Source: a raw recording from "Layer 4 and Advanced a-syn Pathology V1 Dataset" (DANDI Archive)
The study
Alpha-synuclein preformed fibrils, which seed Lewy-like aggregates, were injected into mouse primary visual cortex (V1), and neuronal calcium was imaged there in vivo: layer 4 at 3-6 months after injection, and Thy1-jRGECO1a mice at 11-13 months, an advanced stage.

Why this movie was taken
It is one of many recordings, made to follow V1 activity late after injection; nobody chose it for what it shows. It is a spontaneous activity run (no stimulus listed) in live mouse 1161, 13 months after injection; the file does not say whether it got fibrils or was a control. Two-photon imaging of jRGECO1a, a red calcium indicator in excitatory neurons, brighter when they fire; it does not label aggregates. Left: fluorescence, fixed contrast. Right: same field, rise above each pixel's 30th percentile in this clip, black 0% to white +16%; fine speckle is noise, embossed edges are tissue motion. The clip is 59.6 s, 150 frames about 0.4 s apart, each averaging 4 raw frames (10 per second), then smoothed over neighbouring frames and in space, so brief events are blurred. Frames were rigidly aligned (largest shift 4 px); bleaching was not corrected. Scale not recorded; the view may be rotated or mirrored.

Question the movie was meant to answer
What calcium activity, if any, occurs in this field without a listed stimulus, where and when, and what is instead motion, noise or slow drift in brightness?

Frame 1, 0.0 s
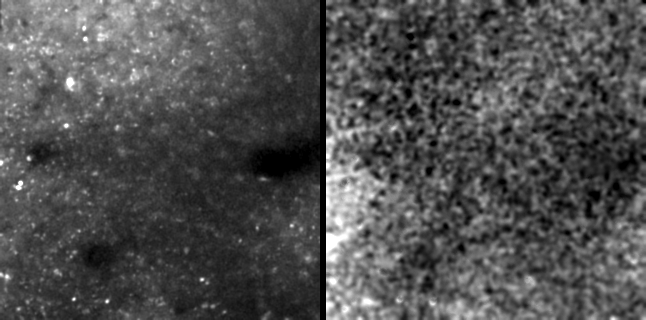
This is the cortex of a live mouse, where jRGECO1a in excitatory neurons reports firing: action potentials open voltage-gated calcium channels, calcium binds the indicator, and fluorescence jumps and then decays over hundreds of milliseconds. Axons, dendrites and synaptic input also contribute, as a diffuse neuropil glow. With no stimulus listed, any activity here should come from ongoing recurrent, thalamic and state-dependent drive. Fibril-seeded pathology might alter that drive, but this animal's treatment is unknown and aggregates are unlabelled.

The tissue here is mostly dim neuropil, with few resolvable cell bodies. Small, faint rings in the brighter region may be somata with indicator excluded from the nucleus. The dark gaps are probably blood vessels, which lack indicator and shadow the tissue beneath. The many compact bright puncta could be indicator accumulated in lysosomes, as known for jRGECO1a, or lipofuscin in an aged brain; brightness alone does not make them active.

No single neuron stands out as firing. Instead, the neuropil along one flank sits well above its baseline, reaching the +16% ceiling at the margin, with a weaker rise along the adjoining border. Its broad, graded extent would fit a shared neuropil event, but tissue displacement or slow drift could produce it too; whether it decays within seconds will help separate these.

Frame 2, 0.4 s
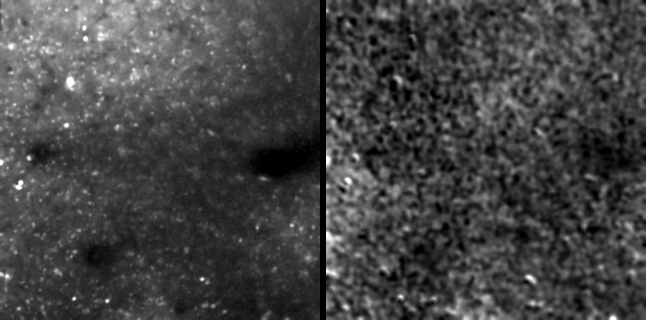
The raised neuropil along the flank has lost about 40% of its excess over baseline within about 0.4 s, leaving a weaker glow strongest near the margin. That speed argues against slow drift or bleaching. It could be the tail of a shared calcium signal, since jRGECO1a is known to fall over hundreds of milliseconds once calcium is pumped out of axons and dendrites.

The brain also moved in this interval, however. Bright puncta in that flank and far from it now carry paired bright and dark crescents, the mark of stable structures displaced slightly, not of calcium entering them. A small tilt or shift in depth, probably from breathing or body movement, could bring different tissue into focus along one side and change its brightness just as quickly. Because the fall coincides with displacement, I favour motion, without ruling out a neuropil event. No soma brightens as a whole, so no individual neuron's firing is resolved.

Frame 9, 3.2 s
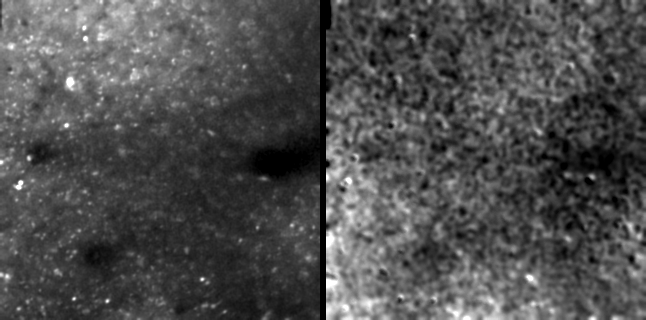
The neuropil along the same flank and adjoining border brightens again, most broadly by 3.2 s, after a dip at 0.8 s and a smaller rise at 1.6 s that had faded by 2.4 s. This waxing and waning over about a second again argues against slow drift.

Tissue displacement follows a different course: paired crescents on the stable puncta are strongest at 0.8-1.2 s, when the neuropil is near its lowest, and weaker by 3.2 s, when it is brighter. Sideways movement alone therefore explains the glow poorly, and I would soften my earlier preference for motion. A tilt or depth change remains plausible, because the rise keeps its place at the margin while tissue around the large dark gap stays low. A repeating volley of synaptic and axonal calcium could look similar.

One faint ring in the flank at 2.4-2.8 s might be a soma, but it barely exceeds the speckle. No neuron convincingly fires.

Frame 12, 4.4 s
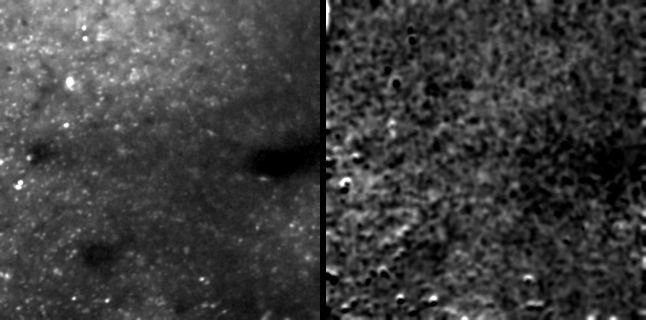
The shared neuropil glow peaks at about 3.6 s, spreading from the flank across much of the field, then falls through 4.0 s to near its earlier low by 4.4 s. Calcium clearance after a diffuse synaptic and axonal volley could produce a fall this fast.

The stable puncta soften as the neuropil peaks: at 3.6-4.0 s their cores lose about a tenth of their contrast while their total light hardly changes. Structures that hold indicator but do not respond should not blur because calcium rises, so the brain is probably moving within these moments or leaving focus, and this glow is likely at least partly movement. By 4.4 s puncta across the field carry crescents all facing roughly the same way, so the tissue has shifted together, and the same pairing of low neuropil and strong displacement occurred at 0.8-1.2 s. Arousal does not settle the question, because in mouse V1 it is followed first by depolarization and then by hyperpolarization (PMC5883328), so activity could rise or fall around a movement.

A short oblique streak beside the lower dark gap, emerging at 4.0 s, could be a dendrite, but embossing is likelier. No soma convincingly fires.

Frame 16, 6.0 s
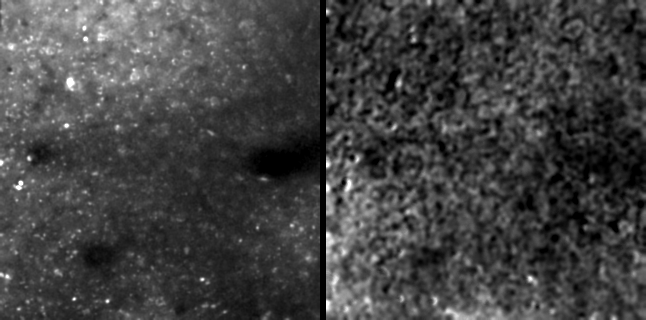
The neuropil along the flank and adjoining border brightens for another round, building from 5.2 s and strongest at the margin by 6.0 s. At 5.6 s a milder rise also reached across the brighter region, then partly faded.

Meanwhile the tissue swings back: the crescents on the puncta weaken by 5.2 s, then reappear by 6.0 s on some puncta with their bright edges facing a different side. Glow and displacement now coincide, so low neuropil does not simply accompany any shift; direction or depth may matter. The oblique streak fades along with the first displacement, which supports embossing over a dendrite.

At 6.0 s faint rings emerge, one beside a dark gap and another over a ring-shaped probable soma in the brighter region. Several outlines sharpening together, without whole cells brightening, better fit somata coming into focus than firing. A recurring tilt or depth change remains likeliest for the flank, though synaptic and axonal calcium could contribute.

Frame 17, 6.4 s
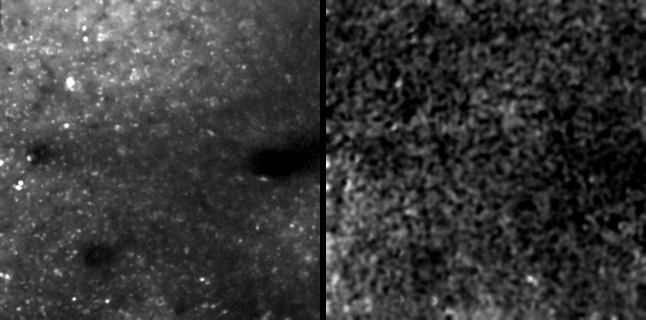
The neuropil settles back towards baseline across most of the field by 6.4 s, while the flank and adjoining border keep a weaker glow, strongest at the margin. The crescents on stable puncta soften over the same 0.4 s but keep their orientation, so the tissue is probably partway back to its usual position.

The faint rings seen at 6.0 s, including the one over the probable soma in the brighter region, have sunk into the speckle. A jRGECO1a transient could also fade this quickly, but no cell body filled with signal first, and the outlines disappeared together as displacement eased. This supports somata shifting through focus rather than firing.

Glow and displacement now decline together, as they had risen together by 6.0 s, which fits a tilt or depth change acting mainly on this flank. A decaying volley of synaptic and axonal calcium could still contribute to the wider dimming. No individual neuron is resolved as active.

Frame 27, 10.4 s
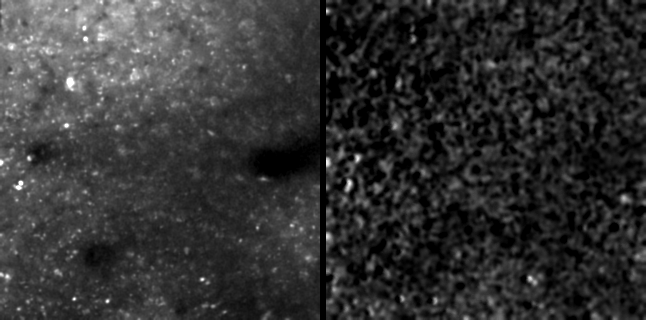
The neuropil goes through another slow cycle, now much weaker. The flank glow left at 6.4 s has largely gone by 7.2 s, then returns along the adjoining border at 8.4 s and peaks near the corner where the two margins meet at 9.6 s. By 10.4 s it is back near baseline. The puncta stay equally sharp throughout, so this cycle gives less support to a depth change than the one at 3.6 s, although crescents do sharpen on flank puncta as the glow fades. A local tilt or pulsed synaptic and axonal calcium both remain possible.

A compact, soma-sized patch at the edge of the brighter region stands out at 7.2 s, while the surrounding neuropil is low. It could be a soma or dendrite with a brief calcium rise, since it does not follow the shared glow, but it is only a few percent above its surroundings, fades by about 8 s and shows no clear cell outline. A smaller spot among puncta beyond the large dark gap brightens at 10.0-10.8 s and is as uncertain, as is a faint ring in the dim middle tissue at 10.4 s.

Some puncta stay raised through the glow's rises and falls, so their brightness probably reflects displacement or drift rather than firing.

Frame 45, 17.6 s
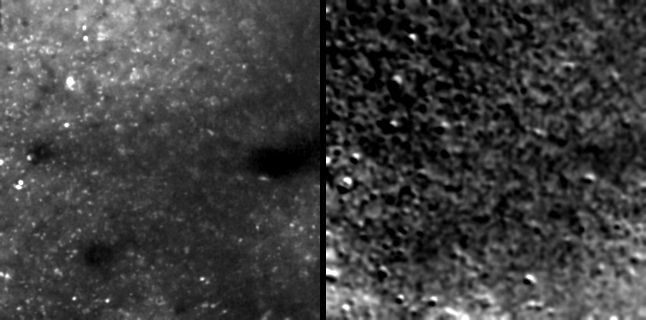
The neuropil stays near baseline for about five seconds, with only weak, shifting patches, and is lowest at about 14.8 s. The earlier slow waxing and waning therefore looks intermittent rather than a steady rhythm, so regular breathing explains it poorly; episodic body or brain movement fits better, although brief pulses could be missed.

Two rises then follow. The first, at 15.6-16.0 s, covers the field modestly while the puncta soften, so it comes with brain movement or defocus. By 16.8 s the puncta are crisp again but carry strong crescents facing roughly the same way, and the neuropil is low. The second builds from 17.2 s and by 17.6 s adds about 7% along the border opposite the brighter region and about 1% in the brighter region itself. The whole field thus rises in the same direction, very unequally, while the tissue holds its displaced position and the puncta stay sharp.

Sideways displacement therefore does not explain the second glow by itself. A tilt could still favour that border, but a graded volley of synaptic and axonal calcium after the movement fits as well; in mouse V1 the first response to arousal is a depolarization (PMC5883328). The bright streaks near the large dark gap match structures already present and have dark partners, so they are displaced, not active. No soma convincingly fires.

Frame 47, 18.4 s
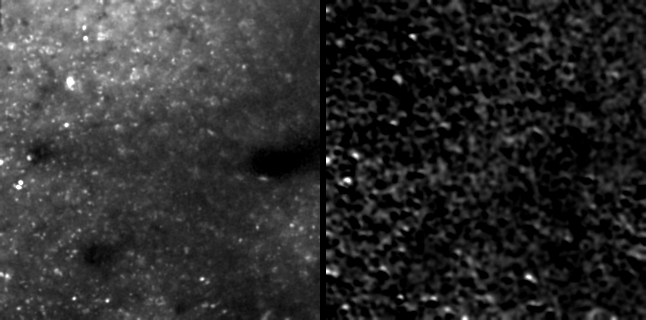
The neuropil gives up its glow in under a second. The border opposite the brighter region loses about a third of its rise by 18.0 s and nearly all by 18.4 s, and the much smaller rise in the brighter region goes with it. The brain does not settle back over this interval: the puncta are still displaced as far, and in the same direction, as at 17.6 s. Their dark partners look weaker mainly because the surrounding neuropil has sunk to the floor of the display.

A glow that comes and goes while the tissue holds still sideways weakens the case for sideways movement as its cause. The puncta also keep their sharpness as it fades, so nothing here shows a change of focus, though a tilt acting mainly on the border is not excluded. Clearance of synaptic and axonal calcium would fit both the speed and the common dimming.

A few puncta keep bright cores against the dim neuropil, because they remain displaced. The streaks beside the large dark gap fade, and no soma shows its own transient.

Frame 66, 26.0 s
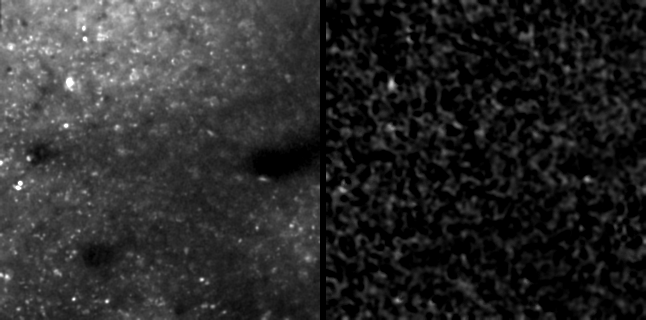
The neuropil returns to weak, brief waxing and waning after the larger movement, and no neuron visibly fires. Crescents on flank puncta are still clear at 19.6 s and largely gone by 20.8 s, so the tissue settles only about two seconds after the large glow ended.

At 22.4 s a modest glow returns where the flank meets the border opposite the brighter region, with little embossing, and it is gone by 23.6 s. Sideways displacement explains this poorly, and the puncta stay crisp; a local tilt or a pulse of synaptic and axonal calcium both remain possible. By 24.8 s a fainter rise spreads across much of the field, but the puncta soften at 24.8-25.2 s and some in the flank show dark cores with bright rims. Stable structures blurring as their surroundings brighten points to movement or defocus for this rise.

By 26.0 s the field is near baseline again. A bright spot marks the large compact body in the brighter region, but it lies on the opposite edge from 18.4 s, so this is probably displacement, not firing.

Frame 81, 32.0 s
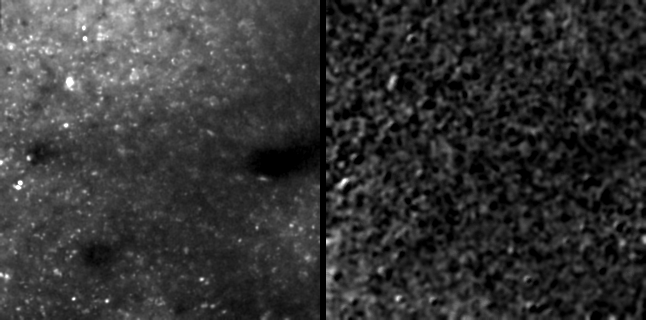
The neuropil passes through two weak, diffuse rises of about 1% separated by a quiet spell, and no soma shows a transient of its own. A faint glow spreads at 27.2-28.0 s, is mostly gone by 28.8 s and stays low at 30.0 s. It then builds again from 31.2 s, and by 32.0 s is strongest near the corner between the side away from the large dark gap and the border opposite the brighter region.

The tissue shifts between 30.0 and 30.8 s, when the bright edge on the paired puncta along that side switches to the other side, but it then holds its new position while the second rise builds. During both rises the puncta are as sharp as at any time nearby. Many look like dark cores within raised neuropil, as indicator trapped in lysosomes would, because it is bright but barely follows calcium (PMC4846379). Dark cores therefore do not show defocus here, and shared synaptic and axonal calcium is a reasonable explanation of both rises, perhaps following the movement. A slight tilt could still explain the bias toward the corner.

The compact body in the brighter region stays raised throughout while its bright part changes shape, which fits displacement better than firing.

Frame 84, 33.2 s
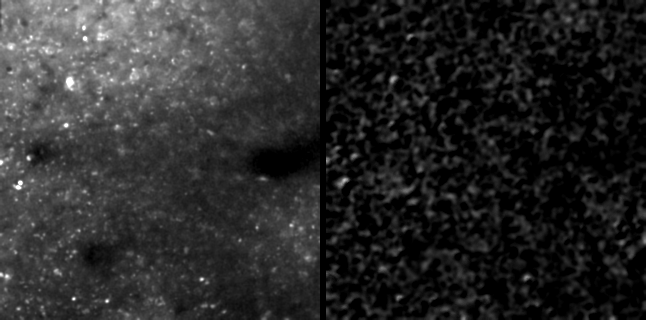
The neuropil loses its second diffuse rise over about a second. The glow near the corner is only slightly weaker at 32.4 s, falls clearly by 32.8 s, and most of the field is at or near baseline by 33.2 s. Clearance of synaptic and axonal calcium could produce this decline, but so could tissue easing back through a small depth change.

The paired puncta keep their bright edge on the same side throughout, with a smaller dark partner by 33.2 s, so sideways displacement eases only slightly as the glow disappears. The puncta do not sharpen as the neuropil falls, which they should if the tissue were coming back into focus. Neuropil calcium is therefore the better explanation of this decline, though a tilt that leaves most puncta equally sharp is not excluded.

The compact body in the brighter region dims alongside the wider field without a separate transient, so displacement remains likelier than firing. No soma convincingly fires.

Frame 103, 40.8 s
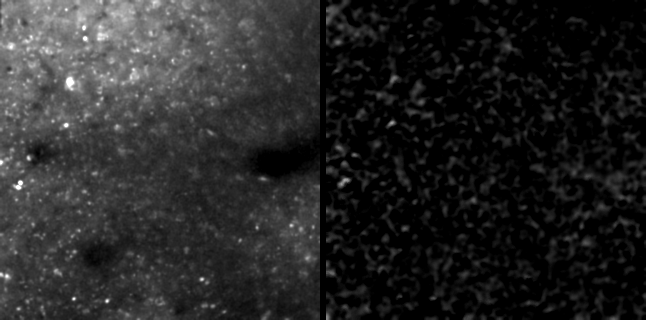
A soma-sized patch at the outer margin of the brighter region brightens by itself, the clearest candidate so far for one neuron's calcium transient. It begins at 36.8-37.2 s, peaks at 37.6 s about 11% above its surroundings, loses half of that by 38.0 s and is gone by 38.4 s. The brain holds one displaced position from 36.8 to 38.4 s, neighbouring structures do not shift, and the patch gains light without an equal dark partner, so embossing does not explain it. The decay, stretched by averaging, fits jRGECO1a, whose half-decay in V1 is about 0.1-0.4 s (PMC6181368, PMC4846379). A brief focus change confined to this spot is less likely. A weaker spot just beyond it follows at 38.8 s.

The neuropil also rises by about 1% across most of the field at 35.2-36.0 s. The paired puncta then carry almost no crescents, but only because the tissue is crossing its usual position: it is already moving and the puncta soften. The glow therefore accompanies the movement's onset, and a depth change or shared synaptic and axonal calcium could cause it. A small ring in the dim middle tissue at 35.6-36.0 s may be a soma passing through focus.

By 39.6 s the displacement has mostly eased and the neuropil is very low, and it stays low at 40.8 s.

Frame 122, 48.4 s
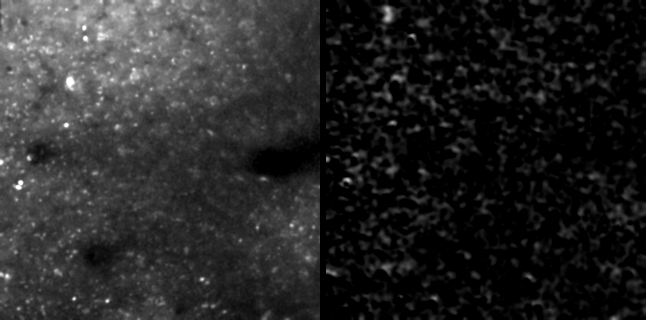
The neuropil shows one clear shared rise in these eight seconds. It climbs by almost 2% across the field from 41.6 s to a peak at 42.8 s, fades through 43.2 s and has gone by 43.6 s. The tissue shifts as the rise begins, but from 42.0 to 45.2 s it holds its position and the puncta stay crisp, so both the peak and the fall occur without visible movement. This is among the better candidates for shared synaptic and axonal calcium. The oblique embossing at 44.8 s reflects that same held displacement, showing more as the neuropil sinks. By 45.6 s most of the field is at its floor, and a modest rise returns at 48.4 s, which argues against bleaching alone explaining the low level.

The compact body in the brighter region carries a bright spot from 42.0 to 46.0 s, loses it by 47.2 s, and shows a bright rim over a dark core at 48.4 s. Its changes follow the tissue's position, so displacement remains likelier than firing.

An elongated patch at the outer margin of the brighter region emerges at 47.6 s and is clear at 48.0-48.4 s, overlapping the site that brightened at 37.6 s. Its return at the same place, without a dark partner, strengthens the case for an active soma or dendrite, although the tissue also shifts between 47.6 and 48.4 s.

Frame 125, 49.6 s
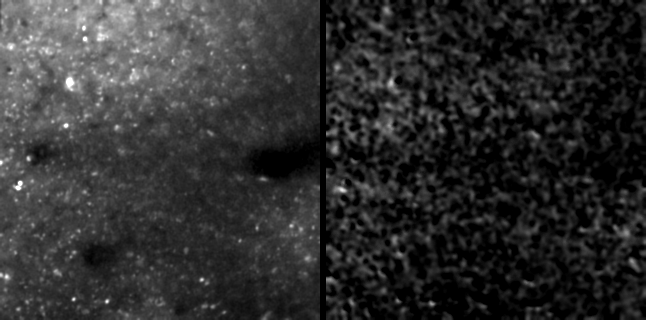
The neuropil brightens progressively over about a second, in another shared rise of about 2% that is still well below the ceiling. At 48.8 s a soft patch, broader than a typical soma here, appears between the compact body and the nearest flank dark gap. By 49.2 s the rise covers the surrounding brighter region and flank, and by 49.6 s most of the field, with the tissue around the large dark gap joining last and least. Recruitment of synaptic and axonal calcium could produce this build-up.

The tissue moves in the same second, however: the bright rim on the compact body shifts from one edge round to another, and on the paired puncta it switches to the opposite side. A depth change or tilt therefore remains at least as likely.

The elongated patch at the outer margin of the brighter region shortens as its surroundings rise. Its inner end fades by 49.2 s, while its outer end is still bright then and weaker, but present, at 49.6 s. A fall spread over more than a second is slow for a single jRGECO1a transient, so repeated firing, a process shared by several branches, or a structure drifting through focus are all possible, and it stays tentative.

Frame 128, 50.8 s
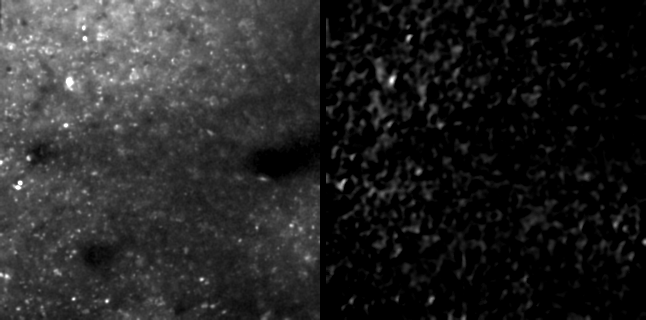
The neuropil gives back its shared rise in under a second. At 50.0 s the glow still covers most of the field and evens out toward the border opposite the brighter region. It then falls clearly by 50.4 s, and by 50.8 s most tissue is near baseline, with weak remnants in the flank and brighter region. The tissue around the large dark gap joined last and is among the first to go. This need not mean a travelling wave, since the weakest part of a single graded rise would cross the black floor last on the way up and first on the way down.

The compact body and paired puncta keep bright edges on roughly the same sides throughout, so sideways displacement persists while the glow disappears. Clearance of synaptic and axonal calcium fits this decay. The dark-cored puncta at 50.0 s do not decide the matter, because indicator held in lysosomes would lag a calcium rise around it, but the puncta also sharpen by 2-3% as the glow falls, which leaves room for a small focus change.

A punctum-sized spot emerging in the middle tissue by 50.8 s is too small to call a soma. No neuron convincingly fires.

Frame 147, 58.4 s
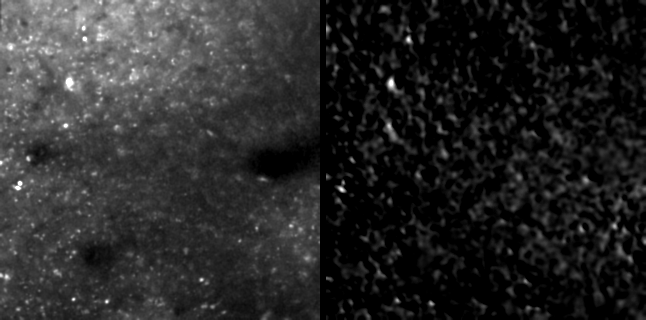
The neuropil goes through two more weak shared rises with a quiet spell between. By 52.0 s a modest, fairly even glow of about 1% spans nearly the whole field, then largely fades by 53.2 s. The tissue holds one position from 50.8 to 52.4 s and the puncta are at their sharpest nearby as the glow builds, so neither a shift nor defocus accompanies the rise. This makes it one of the better candidates for shared synaptic and axonal calcium, although the puncta soften slightly during the fall. As it fades, a faint soma-sized patch remains in the tissue between the brighter region and the middle, and is gone by 54.4 s. It is a weak candidate for a soma's calcium decay, barely above the speckle.

The tissue then stays low until 56.8-57.2 s, when a rise returns with oblique texture. By 58.4 s that texture has changed direction, and the compact body and a stable punctum below it carry bright edges, so the brain has moved. The glow now favours the large dark gap and the tissue beyond it, reversing the usual flank bias. Over the probable vessel itself, which should lack indicator, the rise is only a small fraction of that in the tissue beside it, so stray light from that tissue can explain it. Tilt or depth change during the movement remains a likely cause of the rise.

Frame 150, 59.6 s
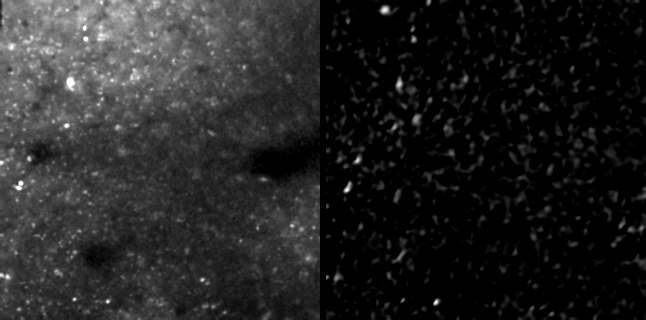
The neuropil loses its last shared rise within about a second: the glow around the large dark gap weakens by 58.8 s and is nearly gone by 59.2 s. A small ring around a dark core in that tissue fades with it, which suits refocusing more than calcium clearance. The brain also shifts, because the bright edges on the compact body and paired puncta have switched sides by 59.6 s.

One compact spot at the outer margin of the brighter region, faint at 58.4 s, climbs to about 11% above its surroundings by 59.6 s and holds its place while those edges switch. Sideways displacement explains this poorly. It lies about one cell width from the patch that fired briefly at 37.6 s and on the outer end of the one at 48.4 s, so a local calcium rise in the same or a neighbouring soma or dendrite is the likeliest reading. A structure entering focus remains possible, and the clip ends before any decay.

Over the minute, this small site is the only one where local activity is reasonably supported, and its 37.6 s transient is the clearest. Several broad glows accompany brain movement or blurring, while those at 32.0, 42.8 and 52.0 s peak with the tissue held still and sharp, and remain better, unproven candidates for shared synaptic and axonal activity.

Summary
In mouse visual cortex, excitatory neurons carrying jRGECO1a brighten when action potentials let calcium in, and neuropil sums calcium from many axons and dendrites. Here the tissue is mostly dim neuropil with few resolvable somata, many stable bright puncta and dark gaps that are probably vessels. One soma-sized patch at the outer margin of the brighter region brightens alone at 37.6 s for under a second, and activity recurs beside it at 48.4 and 59.6 s. Otherwise the neuropil rises and falls together by a few percent: at the flank from 0.0 s, then around 3.6, 6.0 and 9.6 s, followed by about five quiet seconds. The brain shifts strongly by 16.8 s; the neuropil opposite the brighter region peaks at 17.6 s and collapses by 18.4 s while the tissue stays displaced. Weaker rises follow near 24.8, 27.6, 32.0, 35.6, 42.8, 49.6, 52.0 and 58.4 s, most falling within a second or so. The neuropil also sinks about 5% over the minute, mostly in the first seven seconds, when the puncta hardly dim, so bleaching alone does not explain it.

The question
The movie answers this partly. The best evidence for local firing is the 37.6 s patch: it gains light with no dark partner while the tissue holds still, is the size of a soma and decays as jRGECO1a should. In a comparable spontaneous run of another mouse, somata flash by 30-55%, so somatic activity here is sparse and weak, although depth and expression may differ and treatment is unknown. Motion is clear: puncta carry paired crescents at 4.4 and 17.6 s, and bright edges switch sides by 59.6 s. The glows at 3.6, 15.6-16.0, 24.8 and 35.6 s coincide with blurred puncta, so movement or defocus contributes. Those at 32.0, 42.8 and 52.0 s peak with the tissue held and sharp, and are the best candidates for shared neuropil calcium, which in V1 is coherent over at least 200 micrometres (PMC5519560). They are unproven, since a slight depth change could escape notice. Speckle accounts for most fine texture.

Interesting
1. The same small site brightens at 37.6 s, again as an elongated patch at 47.6-49.6 s, and at 58.4-59.6 s, with centres about one cell width apart. One soma with its dendrite, or two neighbours, may be active repeatedly. Moderate confidence for the first event, low for the others. Unaveraged traces with an activity-independent second fluorophore would test this.

2. The 17.6 s glow rises and collapses while the brain keeps the displaced position reached by 16.8 s. Arousal with the movement could drive it: in V1, arousal brings depolarization and then hyperpolarization (PMC5883328). Low confidence, because a tilt at the border is possible. Pupil, locomotion and repeated events, with depth tracking, would test it.

3. Bright puncta far outnumber resolvable somata, keep their places and do not follow the neuropil. Indicator in lysosomes behaves this way and occurs in Thy1-jRGECO1a mice (PMC4846379, PMC6181368); lipofuscin in aged tissue is also possible, and fibril-related change is only a guess. Their stability is certain, their identity is not. Spectral imaging, lysosomal and phosphorylated alpha-synuclein staining, and indicator-free and control mice would separate these.

